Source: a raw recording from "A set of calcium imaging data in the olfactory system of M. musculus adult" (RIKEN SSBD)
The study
The authors use in vivo two-photon GCaMP imaging of the adult mouse olfactory system, from sensory neurons to mitral/tufted cells, to compare activity during nasal airflow and during odors at several dilutions.

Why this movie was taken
It is one trial of many in a series that includes airflow and odor trials (for example benzaldehyde 1:2000). Here the stimulus is an increase in nasal airflow (rates unknown) under artificial sniffing, one cycle per 0.6 s (inferred). The tissue is olfactory bulb glomeruli, probably mitral/tufted cell dendrites (inferred); the GCaMP variant is not recorded. Both panels show the same 441 x 24 µm strip. Top: gray fluorescence, lightly smoothed. Bottom: dF/F against the mean of 36-41 s (4 µm blur, detector offset not subtracted): black no change, red +30%, yellow +80%, white +150% or more, blue -25%, cyan -50%. The 275 frames, each the mean of 3 scans, are 0.102 s apart and cover 36.0 to 63.9 s of a 70 s recording. Stimulus times are not recorded; onset near 43 s is inferred from sampled trials of the series, and the end is unknown. There is no motion or bleaching correction, so shifts in focus or position can also change the colours. The trial was not chosen for what it shows and may be uneventful.

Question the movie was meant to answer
Does calcium signal in this strip change when nasal airflow is increased, and if so where, when and in which direction?

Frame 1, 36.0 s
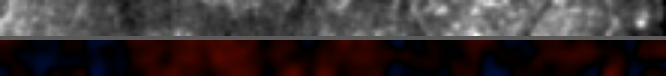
The strip crosses the glomerular layer of the olfactory bulb, where sensory axons from the nose synapse onto the tufted dendrites of mitral and tufted cells. In the mouse, each glomerulus gathers axons expressing one odorant receptor, and periglomerular and short-axon cells shape how strongly its output neurons fire. At 441 µm, the strip is long enough to cross several glomeruli. GCaMP, probably in mitral/tufted dendrites, brightens when calcium enters during synaptic excitation and spiking.

Other work shows that many olfactory sensory neurons respond to mechanical pressure as well as odor, so airflow alone can drive glomeruli, often in time with the sniff. Faster flow could therefore excite some glomeruli, while local inhibition lowers calcium in others.

The tissue is now at rest under artificial sniffing, about 7 s before the inferred onset. Resting fluorescence is uneven, with brighter, mottled neuropil and bright puncta toward one end, probably reflecting indicator expression and dendrite density rather than activity. Calcium sits close to its baseline mean: a dimmer stretch roughly 80 µm long is slightly raised, and small patches elsewhere are slightly lowered. This could be sniff-locked or spontaneous activity, but noise in dim neuropil would look similar, and one frame cannot separate them.

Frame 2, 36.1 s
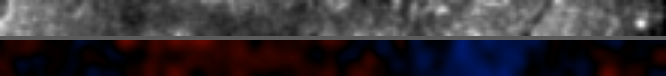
The brightly labelled neuropil has dropped below its baseline mean, together across about 90 µm and most deeply over about 50 µm, a span that one mouse glomerulus could fill (median diameter about 78 µm, PMC12686850). A moment earlier this stretch was mixed and near baseline. Its puncta dim in place without sideways drift, so a lateral shift is an unlikely cause, though a small change in focus could do the same.

If the dip is calcium, the dendrites of one glomerulus are probably in a trough between sniff-driven bursts of input: 0.1 s is about a sixth of the sniff cycle. Local inhibition is possible too. The fall of about 7% in 0.1 s is not too quick for a fast indicator, since GCaMP6f has a decay time of about 150 ms in cortical neurons (PMC7378796), but the variant used here is unknown and a slower one would fit less well.

The dimmer stretch stays slightly raised, which makes pure pixel noise less likely there, while the small lowered patches near the opposite end have mostly faded, as noise would. This precedes the inferred airflow increase, so it shows resting fluctuation; whether it repeats every 0.6 s will test the sniff explanation.

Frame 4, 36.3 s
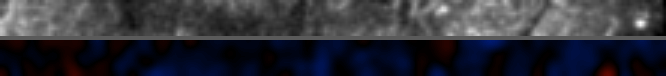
The two stretches of glomerular neuropil are now fluctuating out of step. The dimmer stretch, raised across about 125 µm at 36.1 s, falls to a mixed, near-baseline state within 0.1 s and then slightly below it. Meanwhile the dip in the brightly labelled neuropil deepens a little further, to about 8% on average, then eases into a patchy, shallower one by 36.3 s.

If this is calcium, input to the dimmer stretch is probably waning between sniff-driven bursts, while the bright glomerulus is passing its trough. Other work shows that tufted and mitral cells lock to different phases of the sniff even without odor (PMC7378796), so glomeruli whose dendrites or inputs differ could show such an offset.

The changes are well under 25%, so a slight shift of the tissue in depth remains possible. It would, however, have to spare the far end, whose textured neuropil stays within about 1% of baseline while the other two stretches swing by 6-9%. Structures also hold their positions, arguing against a sideways shift. Less than one sniff cycle has been seen, so rhythm is still untested.

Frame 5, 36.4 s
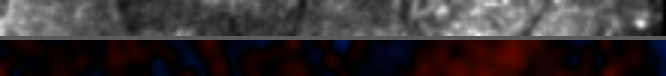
The brightly labelled glomerular neuropil swings from its trough at 36.2 s to above baseline over about 0.2 s, more than half of the climb in the last 0.1 s, probably as its mitral/tufted dendrites receive the next sniff-driven burst of input. The rise spans about 80 µm and reaches roughly 6-8%. It starts near the dark border of this neuropil and becomes weaker and patchier past the dark cleft at its other side, as expected if one glomerulus is driven more strongly than its neighbour. The puncta brighten in place.

GCaMP can rise this quickly when calcium enters, so this upswing fits activity well. The dimmer stretch also climbs, from slightly lowered to mixed, so the two stretches are not simply out of step as suggested before. That shared recovery fits common sniff drive. A small depth movement could also make bright, textured neuropil brighten, but the far end is bright and textured too and has stayed within about 1% of baseline, which makes a whole-tissue movement less likely. A repeat about 0.6 s later would support a sniff or breathing rhythm, without by itself excluding movement.

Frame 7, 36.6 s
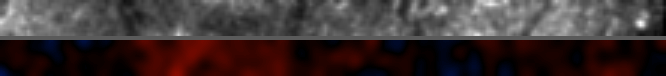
The dimmer stretch is probably one glomerulus, or two adjoining ones, receiving its next burst of sniff-driven input. Its calcium signal rises over about 0.2 s from mixed to roughly 8-12% above baseline, across about 105 µm. The rise largely stops at the dark borders on either side, as expected if dendrites within a glomerulus share the same sensory input while their neighbours do not.

This stretch was also raised at 36.0-36.1 s, so its return 0.5-0.6 s later is the first hint of the 0.6 s sniff rhythm, though one repeat is weak evidence.

The brightly labelled neuropil stays raised at 36.5 s, then falls to a patchy, near-baseline state by 36.6 s, while the dimmer stretch is still climbing. The shared recovery I noted at 36.4 s was therefore only a brief overlap: the bright neuropil seems to lead by 0.1-0.2 s. Different sniff-phase preferences could explain this. One depth movement shared by the whole tissue explains it poorly, because one stretch rises as another falls and the far end stays flat, though uneven movement is not excluded.

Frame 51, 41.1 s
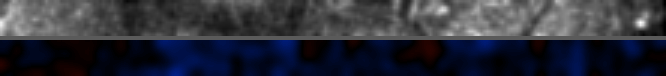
The resting glomeruli fluctuate steadily with the artificial sniff, about 2 s before the inferred airflow increase. Since 36.6 s the bright glomerulus has peaked once every 0.60 s without missing a cycle, swinging between about 8% above and 8% below its mean. In the latest cycle its calcium signal is low at 40.5 s, jumps above baseline within 0.1 s, then sinks below it over about 0.3 s, while the dimmer stretch again lags, by 0.1-0.2 s. The rhythm hinted at earlier is therefore real and regular.

The rise at first stops at the dark cleft, and only 0.1 s later does the tissue beyond it join. Fast rise, slower fall, sharp borders and a far end that shows almost no rhythm favour glomerular calcium driven by each sniff over movement of the whole tissue.

The dimmer stretch responds less evenly. Its peaks range from about 2 to 8% and rise and fall from sniff to sniff, without a steady decline, so a small peak now is not evidence that its drive is waning. Its sniff input, or the local inhibition acting on it, probably varies from breath to breath, and noise in dim neuropil adds to the scatter.

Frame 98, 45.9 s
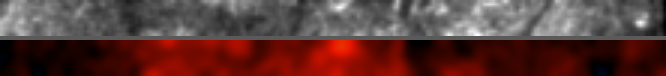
Several glomeruli have switched to a much stronger response, beginning at about 43.5 s. The bright glomerulus rises first, on its expected sniff; the dimmer stretch's neighbour and the tissue beyond the cleft follow within about 0.1 s, and the dimmer stretch about 0.1 s later still. The second sniff drives them hardest, at 44.3-44.5 s, averaging about 40% above baseline in the dimmer stretch, its neighbour and the tissue beyond the cleft, and 27% in the bright glomerulus. Each later sniff evokes less.

Stronger airflow probably excites mechanosensitive axons, since airflow alone can drive sniff-timed firing in mitral/tufted cells (in rats, PMC3027679). Calcium also accumulates: by 45.9 s the dimmer stretch and neighbour, together about 180 µm, still stay about 12-30% up all cycle, the neighbour more steadily. The bright glomerulus falls closer to baseline, but its troughs remain above their resting level, so its whole cycle has been lifted and its bursts are only moderately larger. A narrow dip separates the dimmer stretch from its neighbour, suggesting two glomeruli.

The fading from the second sniff onward may be sensory-axon adaptation or presynaptic inhibition. The far end rises only about 3%, which, with sharp borders and fixed landmarks, favours calcium over movement.

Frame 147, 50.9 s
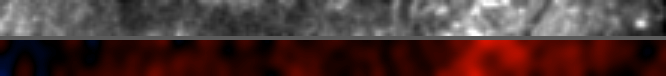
The response is settling from its opening surge to a lower, steady plateau, while sniff-locked signalling continues. The dimmer stretch's neighbour loses much of its raised calcium abruptly, from about 23% to 9% between 46.2 and 46.5 s; the dimmer stretch steps down over the next two sniffs, its peaks falling from 27% to about 15% by 47.4 s. By 50.9 s the dimmer stretch swings between about 15% and baseline, and its neighbour peaks at only about 8%.

The drive has not returned to rest. Averaged over a cycle, both stretches, the bright glomerulus and the tissue beyond the cleft all remain about 4-9% above their resting mean. The bright glomerulus now peaks at about 15%, down from 27% but above its resting 8%, and its troughs stop near baseline instead of 8% below it. Sensory axons have probably adapted to an airflow that is still raised, with presynaptic inhibition perhaps reducing their transmitter release; a partial fall in airflow would look similar.

The neighbour adapts furthest, so the glomeruli differ in how long they hold the signal. The dimmer stretch still peaks 0.1-0.2 s behind the bright one. Landmarks stay put, so movement explains little of the decline.

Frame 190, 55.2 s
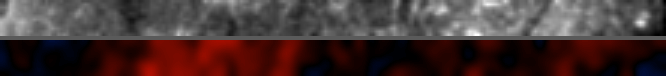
Most of the glomeruli are holding a plateau of stronger sniff drive, with little change since 50.9 s. The bright glomerulus still peaks at about 14% above baseline, against about 15% at 50.9 s and 8% before the response, and its dips below baseline between bursts are shallower than at rest. The dimmer stretch and the tissue beyond the cleft also still peak above their resting levels, at about 13% and 12%. Airflow therefore is probably still raised, and these glomeruli have reached a balance between mechanical drive and adaptation.

The dimmer stretch's neighbour differs: its cycle average has now sunk to its resting level, so its response was mainly transient. Its sensory axons may adapt more completely, or local inhibition may cancel the remaining drive.

The dimmer stretch reaches its peak across about 110 µm, falls close to baseline, then recovers 0.6 s after it was last high. It still peaks 0.1-0.2 s after the bright glomerulus, rising while the latter falls, so differing sniff phases explain the pattern more easily than one shared depth movement, though uneven tissue motion remains possible.

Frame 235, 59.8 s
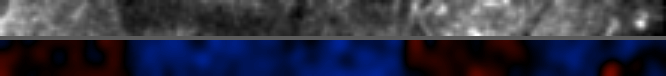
The glomeruli have dropped out of their raised state into an undershoot. Starting with the sniff at about 55.7 s, the bright glomerulus, the dimmer stretch, its neighbour and the tissue beyond the cleft all fall together, and by about 57 s all average below their level before the response. So joint a step suggests that airflow fell then. The neighbour goes deepest, averaging about -15% near 58 s and remaining 9-13% down at 59.8 s; the dimmer stretch cycles between about -4 and -12%, and the tissue beyond the cleft sits near -8%.

Falling below the starting level needs more than loss of stimulus. Sensory axons may remain adapted and release less transmitter, or periglomerular and short-axon cells may be suppressing the dendrites.

The rhythm persists. The bright glomerulus still swings from about 10% below baseline to about its resting mean, and the dimmer stretch is least depressed 0.1-0.2 s after it, so sniff drive remains.

The loss stops sharply at the border with the far end, which stays slightly raised, arguing against uniform bleaching. A fine process at the far end has become more distinct, so a depth shift may contribute, but the compact bright spot at the opposite end keeps its size, which argues against a large one.

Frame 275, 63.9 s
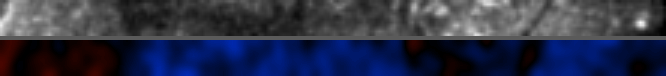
The depressed glomeruli still follow the sniff, so their lowered calcium does not mean their input has stopped. In the last cycles the dimmer stretch starts about 10% below baseline, climbs over roughly 0.3 s to within a few percent of it, then sinks again within 0.2-0.3 s; its neighbour does the same less fully. The bright glomerulus leads by 0.1-0.2 s, swinging between about 5% above and 8% below baseline every 0.6 s, a swing only a little smaller than at rest.

The undershoot has lasted about 8 s and is easing slowly: between 59 and 64 s the neighbour's average recovers from about -12% to -8% and the bright glomerulus from about -5% to -2%, while the tissue beyond the cleft stays near -8%. Slow recovery fits sensory axons regaining sensitivity or local inhibition relaxing, and bleaching alone would not reverse.

A fine process near the bright spot rose from about -8% to +7% and faded again within about 1 s around 60 s, more like a brief local calcium event than lasting refocusing, though slow drift remains possible.

Overall, this trial suggests a local rise after the inferred airflow increase, then a fall below the starting level, while the far end stays slightly raised.

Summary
Sensory axons bring sniff-timed input from the nose to olfactory bulb glomeruli, where it raises calcium, probably in mitral/tufted dendrites, under the control of local inhibitory circuits. At rest (36-43.5 s), calcium cycled every 0.60 s around baseline, with the dimmer stretch lagging the bright glomerulus by about 0.15 s.

At about 43.5 s four stretches of neuropil surged, led by the bright glomerulus. The second sniff, near 44.4 s, gave the peak: about 40% on average in the dimmer stretch, its neighbour and the tissue beyond the cleft, 27% in the bright glomerulus. Stronger airflow probably drove mechanosensitive axons, which then adapted or were presynaptically inhibited. From about 48 to 55.5 s most stretches held a lower plateau above rest, while the neighbour sank to its resting level.

Between about 55.7 and 57 s all four fell together below their starting level, the neighbour deepest (about -15% near 58 s), probably because airflow fell. They had partly recovered by 63.9 s, except the tissue beyond the cleft, and still followed the sniff.

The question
Yes for the calcium signal: it rises at about 43.5 s, in all the sniff-locked neuropil, and falls below baseline from about 56 s. The far end, which has almost no sniff rhythm, changes by only about 3%. The bright glomerulus is lifted through its whole cycle more than its bursts are enlarged (peak-to-trough about 20% at the height of the response, 15% at rest).

Attribution to airflow is less certain, because stimulus times are not recorded. In a benzaldehyde trial of the same strip, signals step up near 43.9 s and down near 55.7-56 s, which supports a stimulus of about 12 s in both. That trial shows a different pattern: the far end rises about 10%, the dimmer stretch falls about 5% during odor and rises afterwards. The pattern here is therefore not a fixed drift of the recording. Lateral movement is negligible; a small focus change could still contribute, and unsubtracted detector offset makes the percentages approximate.

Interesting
1. The rise ends in an undershoot lasting at least 8 s. It could be an after-effect: adapted sensory axons, presynaptic inhibition or suppressed dendrites. In other work, odor-evoked mitral/tufted suppression mostly survived GABA-B blockade (PMC8578712), which favours direct inhibition of dendrites if the same holds here. The neighbour undershoots after benzaldehyde too, whereas the dimmer stretch does not, so it may follow a glomerulus's own excitation. Dilated blood vessels absorbing light, or focus drift, could mimic it. Vary airflow duration, record axons and dendrites separately, block GABA-B receptors, and image a calcium-insensitive marker.

2. Adjoining glomeruli keep different sniff timing. The dimmer stretch follows the bright glomerulus by 0.13-0.19 s before, during and after the response, and by 0.14 s at rest in the benzaldehyde trial; its neighbour follows by only about 0.09 s. Receptor, position in the nose, local inhibition or the mix of tufted and mitral dendrites, which lock to different phases (PMC7378796), could set this. I am fairly confident of the order. Align many cycles to measured pressure, and vary sniff rate.

3. Glomeruli process the same inferred step differently: the neighbour surges and adapts back to rest within about 10 s, while the dimmer stretch and the bright glomerulus keep a plateau. They may signal airflow change and sniff strength respectively. This is speculative. Repeat graded steps, and test whether axons already differ or local circuits create the difference.

